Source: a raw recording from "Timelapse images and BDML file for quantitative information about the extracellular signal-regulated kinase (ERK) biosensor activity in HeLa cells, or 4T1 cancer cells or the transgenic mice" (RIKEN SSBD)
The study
The dataset uses hyBRET-ERK, an ERK activity biosensor carrying YFP, CFP and the luciferase RLuc8. Phosphorylation by ERK raises its yellow/cyan ratio, read by fluorescence (FRET) or bioluminescence (BRET). Mouse 4T1 mammary cancer cells expressing it were injected into the tail vein of nude mice, and metastases were imaged through the intact body.

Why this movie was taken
It is the vehicle-only control for a companion movie with the MEK inhibitor PD-0325901 (5 mg/kg). An anaesthetised BALB/c nude mouse, head at bottom, is filmed 2-3 weeks after cell injection. Substrate (diacetyl coelenterazine-h) plus vehicle was injected intravenously before frame 1 (delay unknown); no pre-injection frame. Left: bright-field reference. Middle: cyan plus yellow luminescence (grey, gamma 0.55), dependent on substrate supply, tumour size and depth. Right: yellow/cyan ratio as hue, blue 0.25 (lower ERK activity) through green to red 0.70 (higher); brightness follows luminescence. Grey patches mark camera saturation; ratios beside them, or where signal is very dim, are unreliable. Tissue alters the ratio, so compare hue over time at one site, not between sites. Nine frames, 5 min apart (0-40 min), each luminescence exposure 4 min; filtered, smoothed and background-subtracted per frame; fixed contrast. Pixel size unknown.

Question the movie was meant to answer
Without MEK inhibitor, how do luminescence and the BRET ratio at each metastatic site behave over 40 min?

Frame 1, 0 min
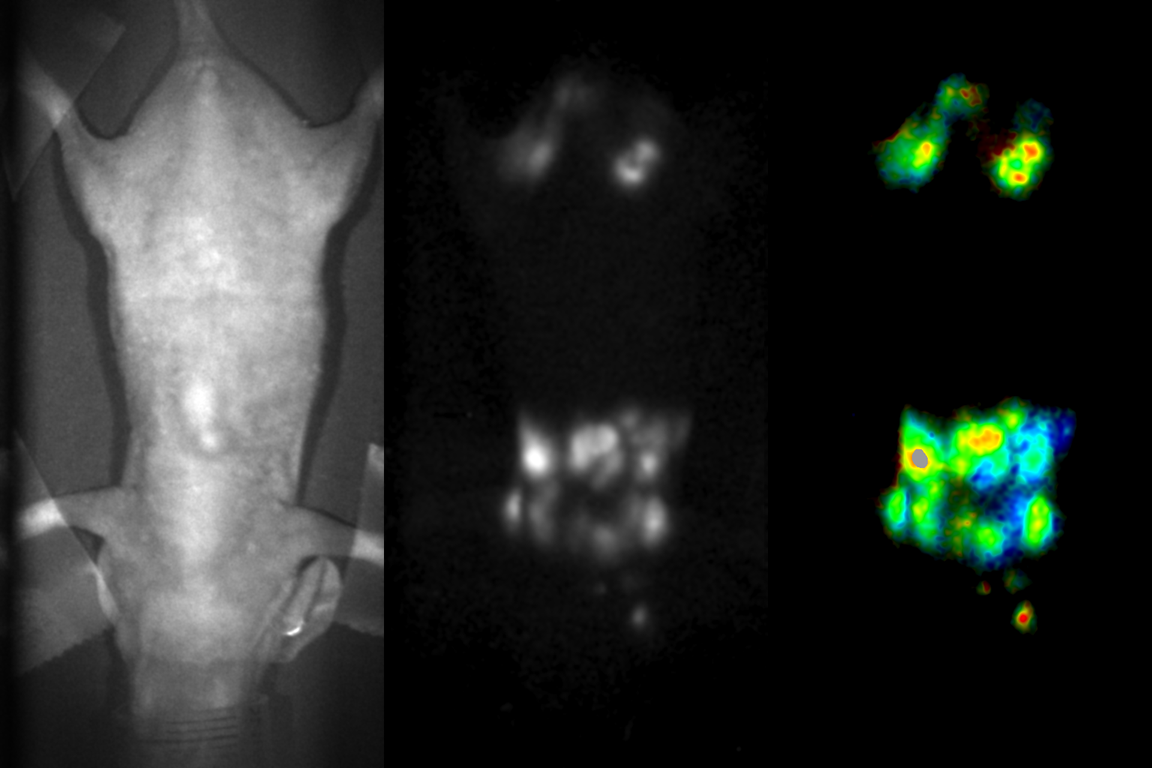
Colonies of 4T1 mammary cancer cells are growing inside a living mouse, each cell carrying its own reporter of ERK, the kinase at the end of the RAS-RAF-MEK growth pathway. Blood delivers the coelenterazine derivative, cellular esterases presumably free it, and RLuc8 oxidises it, passing energy to the fluorescent proteins. When ERK phosphorylates the sensor, it changes shape and more energy reaches YFP, raising the yellow/cyan ratio. Total light therefore mainly reports substrate supply and viable tumour mass, while the ratio reports the balance of ERK and phosphatase activity.

Substrate has already reached the tumours: many foci glow across the chest at forelimb level, one so strongly that it saturates the camera, with others flanking the pelvis and a small one toward the neck. Cells injected into the tail vein first meet the lung capillaries, so some chest foci are probably lung colonies; the pelvic ones could lie in bone or soft tissue. Most sites show middling ratios with higher cores, but depth and saturation forbid ranking their ERK activity.

With vehicle alone, MEK should keep feeding ERK. The test is whether each site's ratio holds as substrate is consumed and cleared, giving the baseline for judging the inhibitor.

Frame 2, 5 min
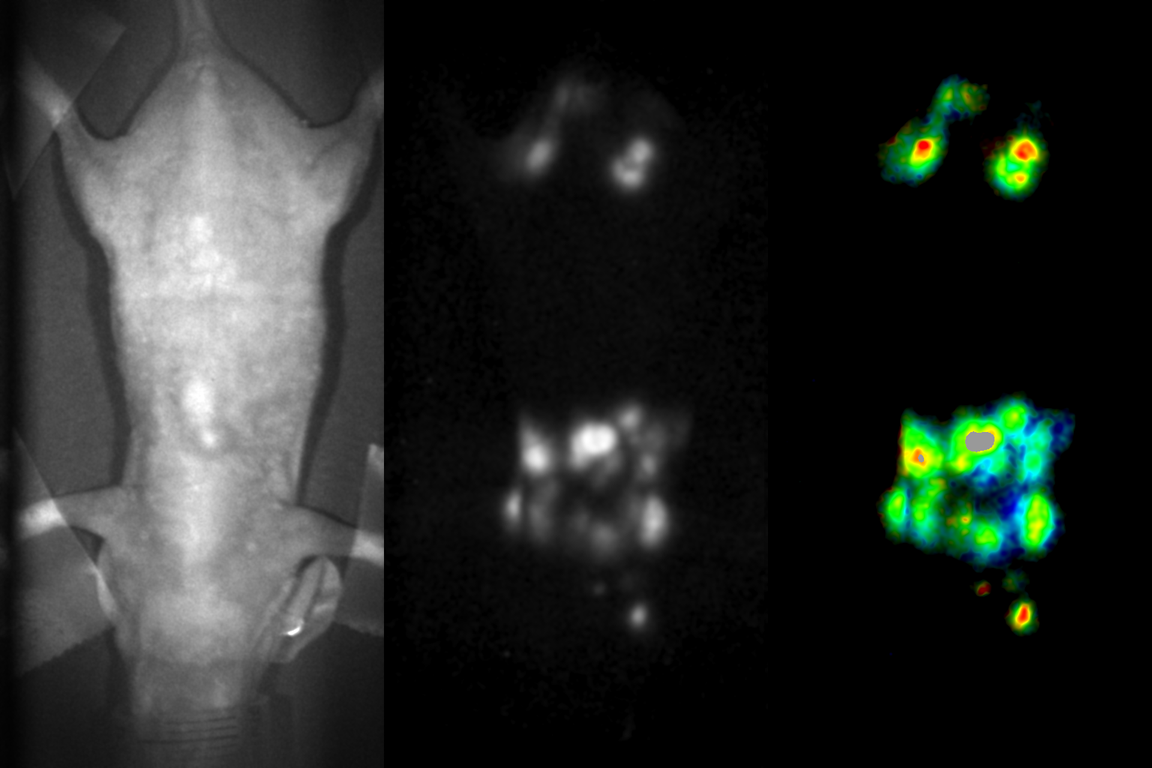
Substrate supply is changing separately at each colony, so neighbours gain and lose light over the same five minutes while the animal's total hardly moves. The central chest focus has brightened enough to saturate its core, a neighbour toward the tail has roughly doubled, and the small focus toward the neck is more than twice as bright. The lateral chest focus that was saturated has dimmed and almost left saturation, and a smaller focus on the opposite side of the chest has lost nearly half its light. At the pelvis the single core and the tail-side lobe of the pair have brightened by about a third while the diffuse light around the single core faded. Five minutes is too short for tumour growth to explain this; uneven perfusion, with substrate arriving in some colonies while it is used up in others, is more likely.

Most readable chest sites keep nearly the same ratio, as expected if MEK keeps supplying ERK. The pelvic colonies differ: the single core and, less clearly, the tail-side lobe of the pair now read higher. ERK may have risen there, but a shift in light toward deeper cells, whose cyan is absorbed more by tissue, could do the same. One interval cannot separate these. The central core's ratio is now unreadable.

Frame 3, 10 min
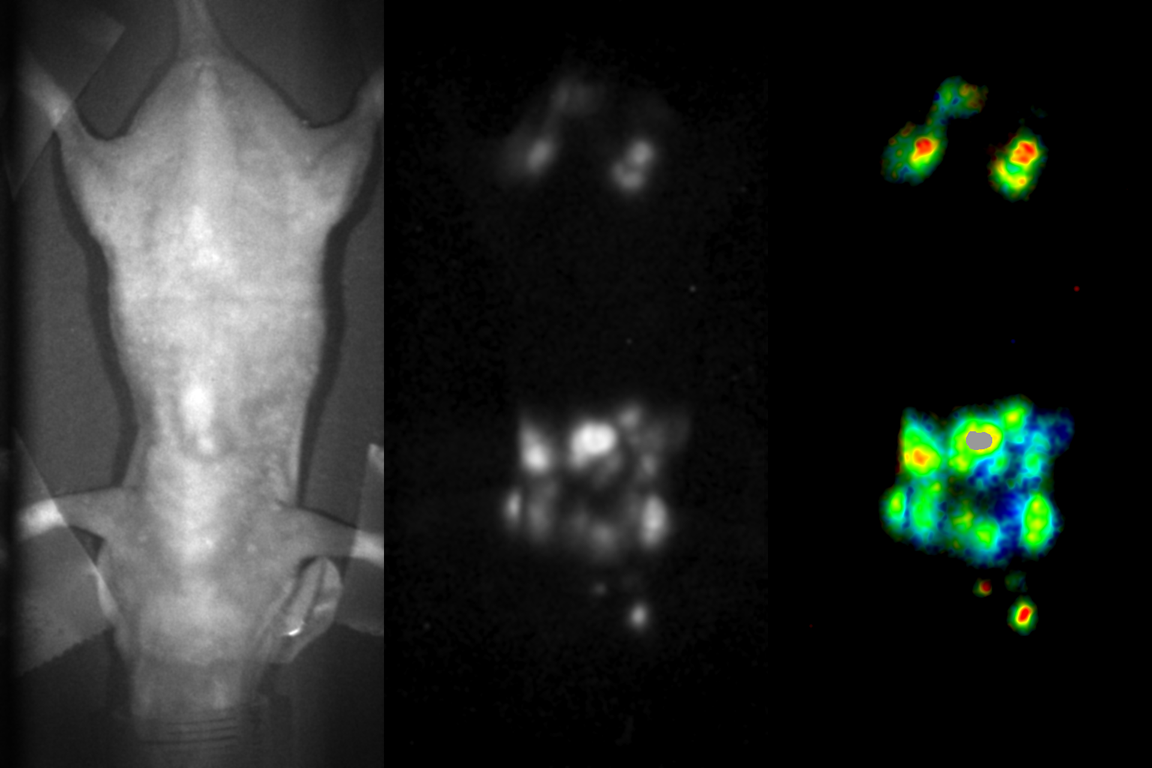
The pelvic colonies are now running lower on substrate while the chest barely loses light and its ERK signal holds. Both pelvic colonies have dimmed, by about a third overall, and the head-side lobe of the pair has lost more than half its core brightness, so its tail-side partner now dominates. The lateral chest focus has lost enough light to leave camera saturation. The central chest colony stays saturated and the focus toward the neck is about as bright as before. Local delivery and clearance probably still differ between colonies, since cell loss would hardly be this quick.

Coming out of saturation makes the whole lateral chest core readable, with a ratio above that of the tissue around it. The other bright chest foci barely shift, consistent with MEK continuing to phosphorylate ERK as phosphatases remove the phosphate. In the paired pelvic focus, the high ratio belongs to the tail-side lobe and has changed little, while the fading head-side lobe stays at a lower, middle-to-upper ratio. The single pelvic core has not climbed further. Together these argue against a steady ERK rise shared by all pelvic sites.

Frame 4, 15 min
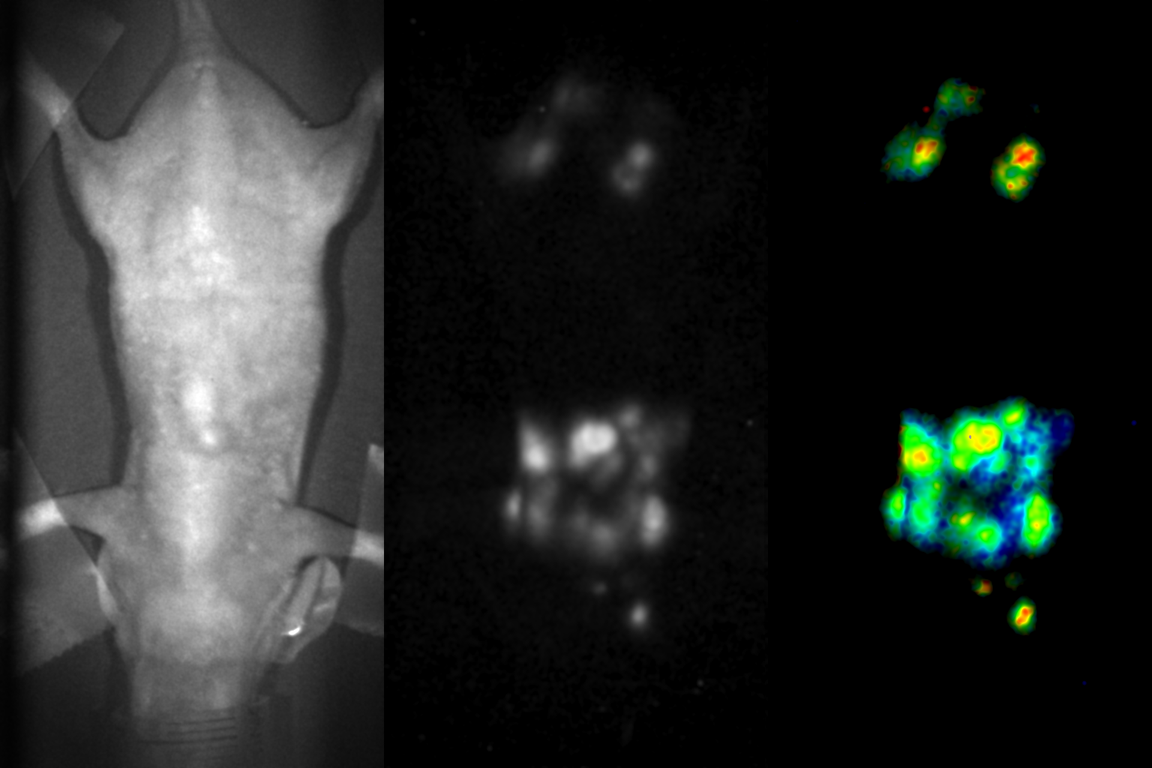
The colonies are using up or losing substrate faster than blood replaces it, most clearly at the pelvis, where both foci have dimmed again and the head-side lobe of the pair has faded more than its partner. The central chest colony has now also dropped almost entirely out of saturation. Its core is readable again at an upper-middle ratio like its rim, though values beside the last saturated speck remain doubtful. The other bright chest foci keep nearly the same ratio, as expected if the balance between MEK and the phosphatases is unchanged.

The earlier high readings have not continued to climb. The single pelvic core and the focus toward the neck read slightly lower, and the head-side lobe has become patchy. A small fall in ERK activity is possible, but in these dimming or small foci, noise and shifting depth of emission are at least as likely. This weakens the case for a sustained pelvic ERK rise.

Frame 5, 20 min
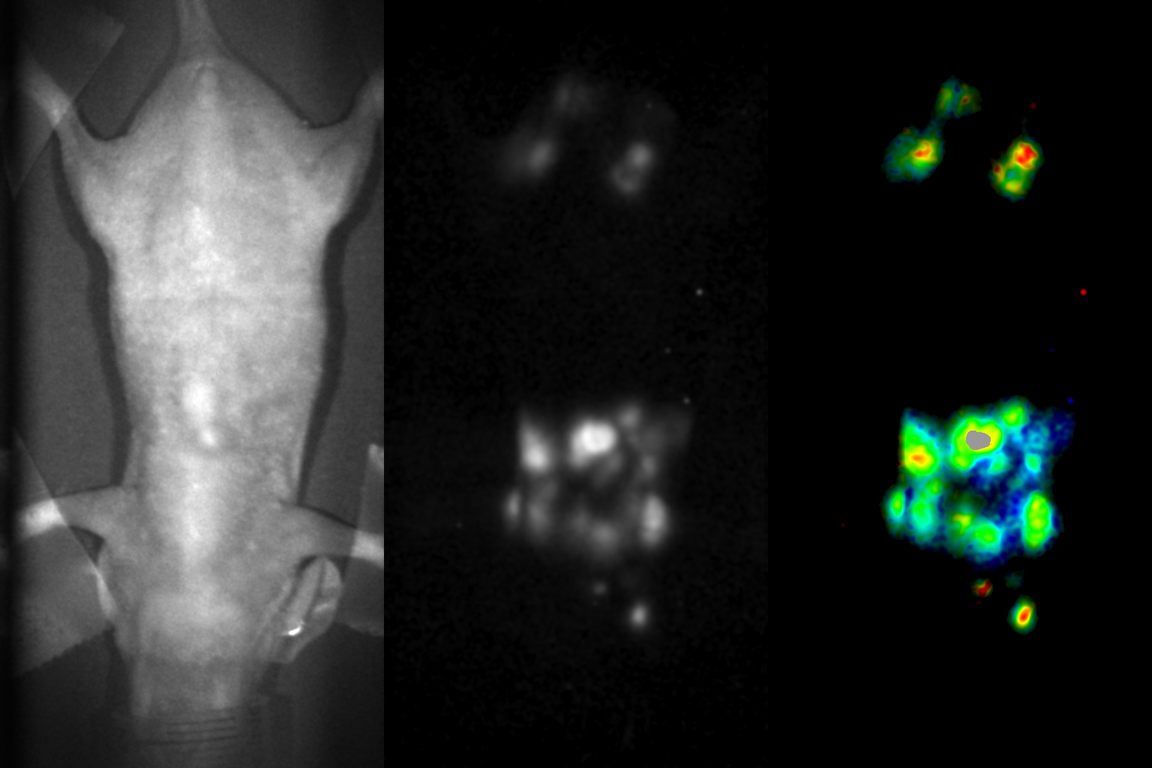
The central chest colony has regained some light: its core is saturated again after almost escaping saturation at 15 min. Its decline was therefore not steady substrate exhaustion. A small change in perfusion or substrate release could lift a colony sitting this close to the camera's limit, and tumour growth is too slow to do so. Most other chest foci and the pelvic colonies change little in brightness, so supply roughly keeps pace with consumption there; the outermost focus on the lateral colony's side is an exception, losing about a fifth of its light.

ERK signalling still looks broadly steady. The central colony's rim keeps its upper-middle ratio, the lateral chest core reads only slightly higher, and the focus toward the neck stays high. In the pelvis, the single core's high-ratio area has shrunk a little while the tail-side lobe of the pair reads slightly higher. These small, opposing shifts argue against a body-wide change in ERK activity and, in dim foci, could be noise. MEK input and phosphatase removal probably remain near balance.

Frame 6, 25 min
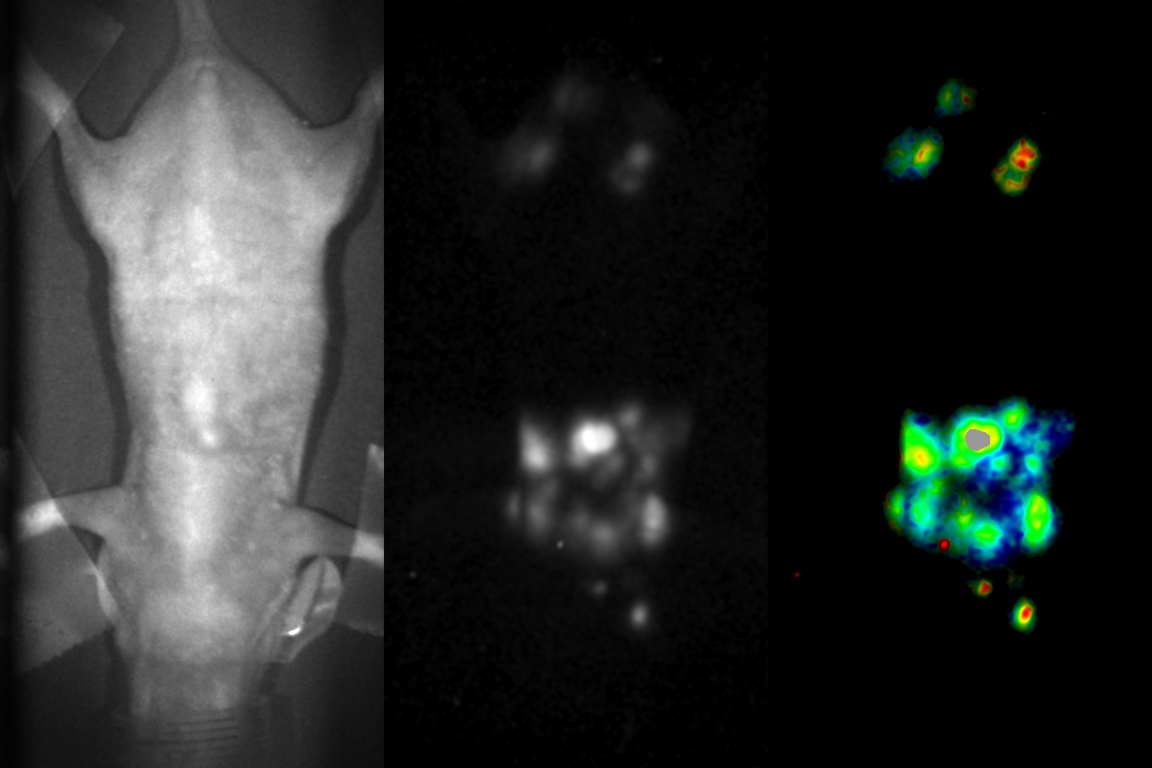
Substrate is falling further in the pelvic colonies while the central chest colony stays well supplied. Both pelvic foci have dimmed, by about 30%, and so has the faint light linking the single focus to its weak tail-side neighbour. The central chest core is still saturated and most chest foci have nearly kept their light, but the outermost focus on the lateral colony's side has lost half of its own within this one interval. Such a loss in one chest colony beside a steady neighbour points to local perfusion or substrate turnover rather than cell loss.

ERK activity shows no large change. The lateral chest core has slipped back, so the slight rise I noted at 20 min was probably fluctuation, and several other chest colonies also read a touch lower; each step is too small to count as a fall in ERK on its own. The single pelvic core reads lower too, while the head-side lobe of the pair is patchier with higher spots as its light fades, which is probably noise. The focus toward the neck holds its ratio, consistent with continued MEK input. The new high-ratio point among the chest foci is probably a detector hit, not a new colony.

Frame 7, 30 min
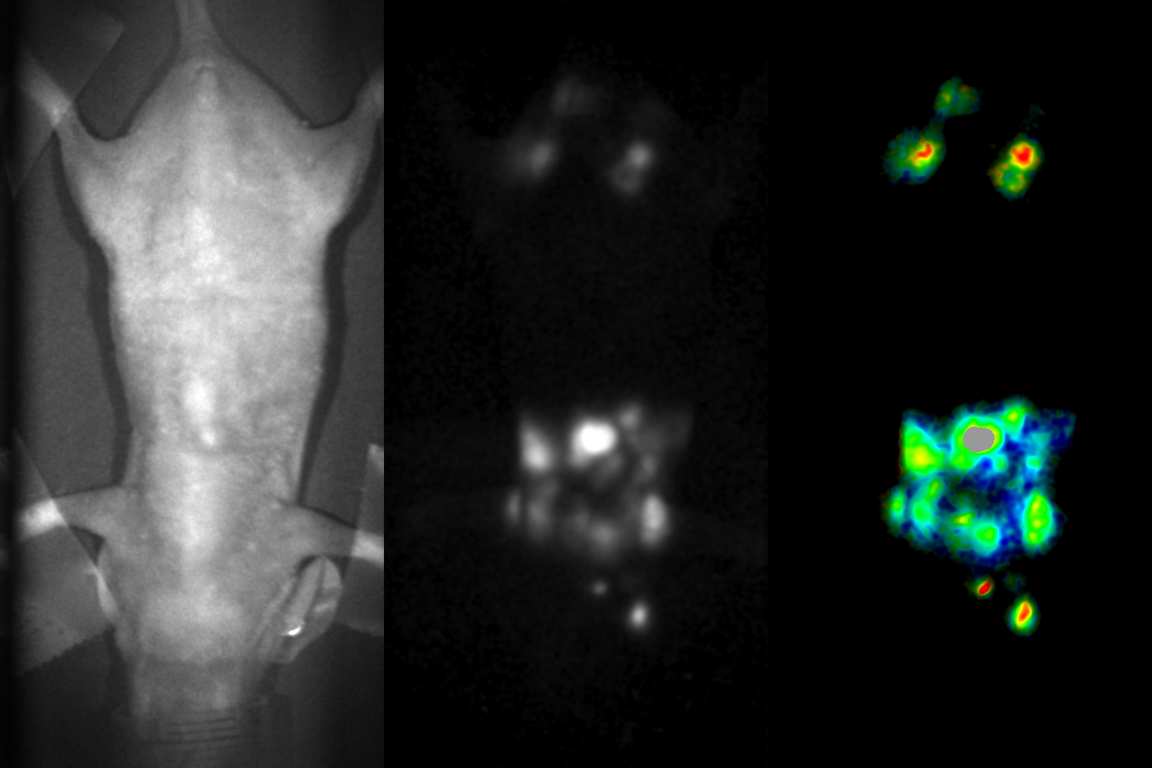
Substrate supply has picked up across the animal, so the decline I described at 25 min was not lasting depletion. The focus toward the neck has nearly doubled to its brightest so far, both pelvic foci have regained about their 20 min brightness, still half of what they began with, and the weak link from the single focus to its tail-side neighbour has returned. The central chest colony's saturated core has widened, and the outermost chest focus that halved at 25 min has partly recovered. Brightening at distant sites together suggests a shared cause, perhaps a change in blood flow under anaesthesia or a release of circulating substrate; tumour growth is too slow.

The single pelvic core now reads higher, and the tail-side lobe of the pair is more evenly high. A local ERK rise is possible, but substrate reaching deeper cells would also redden the emerging light. The head-side lobe has lost most of its high spots as light returned, supporting noise. Most bright chest foci barely shift, so there is still no abrupt body-wide ERK change and MEK input probably persists. The isolated high point at the chest has vanished, as expected if it was not a colony.

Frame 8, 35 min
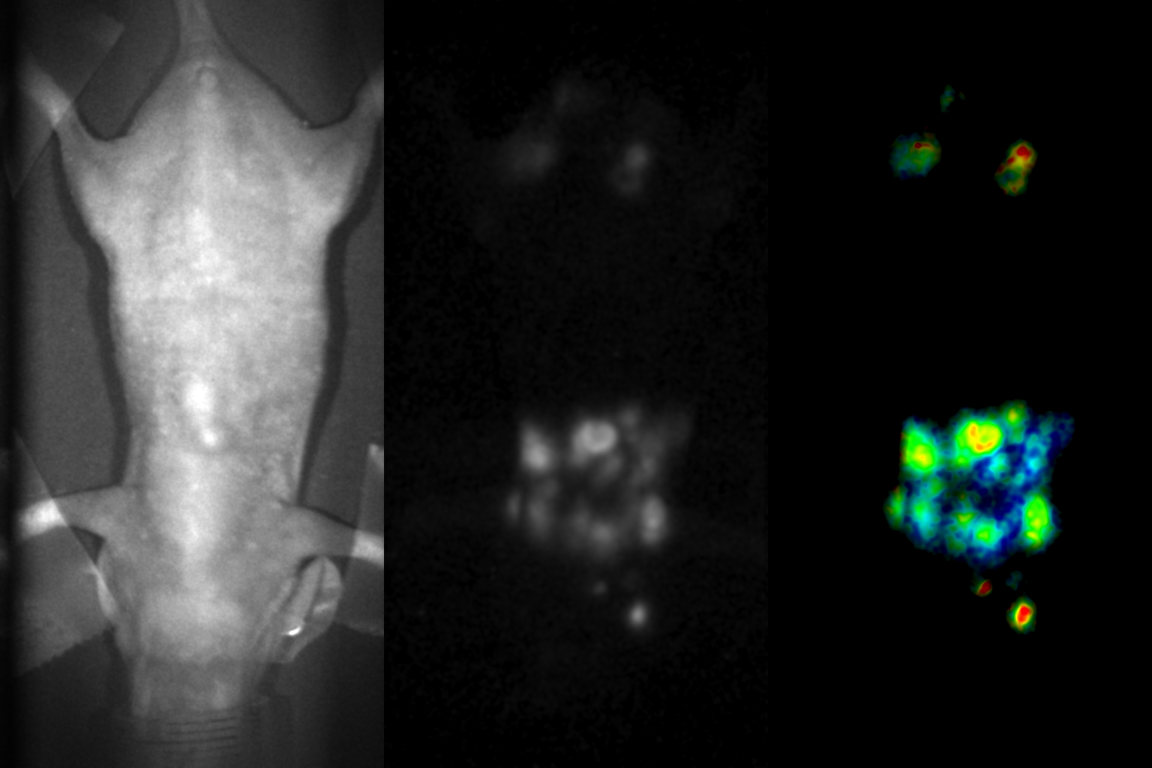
Substrate supply, or another requirement of the light reaction, has fallen across the animal, so the recovery I described at 30 min was only a brief rise. Chest and neck colonies have each lost almost half their light and the pelvic ones about 60%. The central chest colony has left saturation completely, and the single pelvic focus's weak tail-side neighbour has almost disappeared. Distant colonies falling together fits a shared cause, probably declining circulating substrate or altered blood flow. Cell death is unlikely to act this fast at every site.

ERK activity does not fall in step with the light. The central core, now fully readable, has the same upper-middle ratio it had when last readable at 15 min, with slightly higher patches, although it is far dimmer. This is the best evidence so far that the ratio there is largely independent of substrate, and it fits continued MEK input. The chest has not been perfectly flat, however: the lateral core and most other readable chest colonies have drifted slowly lower since the first minutes, so a slight decline in ERK activity cannot be excluded. The single pelvic core's high area has shrunk to a dim remnant, so its 30 min rise was not sustained. The paired focus's tail-side lobe stays high but patchy, where low light makes noise likely.

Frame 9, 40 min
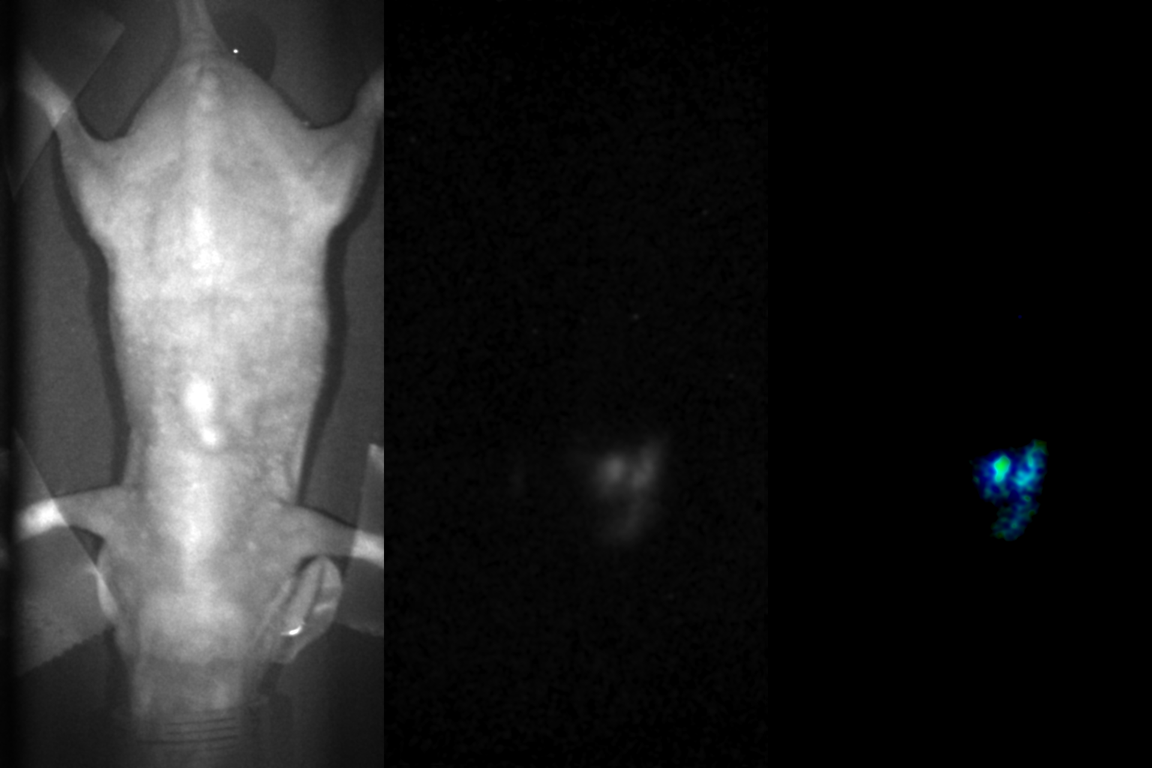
Most tumours have abruptly lost the conditions RLuc8 needs to make light. The pelvic colonies, the neck focus and the bright central and lateral chest colonies have gone almost completely dark, leaving about a tenth of the light of five minutes earlier. One small core just headward of the central colony has not dimmed at all, and a patch beside it keeps about half its light. Gradual substrate clearance, a shorter exposure or a blocked camera should not erase the brightest foci and spare weaker neighbours. Body-wide circulatory or respiratory failure is a plausible guess: RLuc8 needs oxygen, and in another study tumours carrying firefly luciferase went dark in mice killed after receiving substrate and glowed again when air was injected (PMC3723249). Colonies close to residual lung air might therefore glow longest. The skin also looks slightly paler, and what looks like a urine drop has appeared near the tail base, which would fit circulatory collapse and sphincter relaxation but also ordinary voiding. The 35 min dimming may have been the start of this.

The surviving core keeps a low-to-middle ratio, much as that spot read before. Elsewhere the ratio is unreadable, so ERK's response is unknown. The usable vehicle baseline therefore ends at 35 min: fluctuating light with a broadly steady, slowly declining ratio at the chest sites.

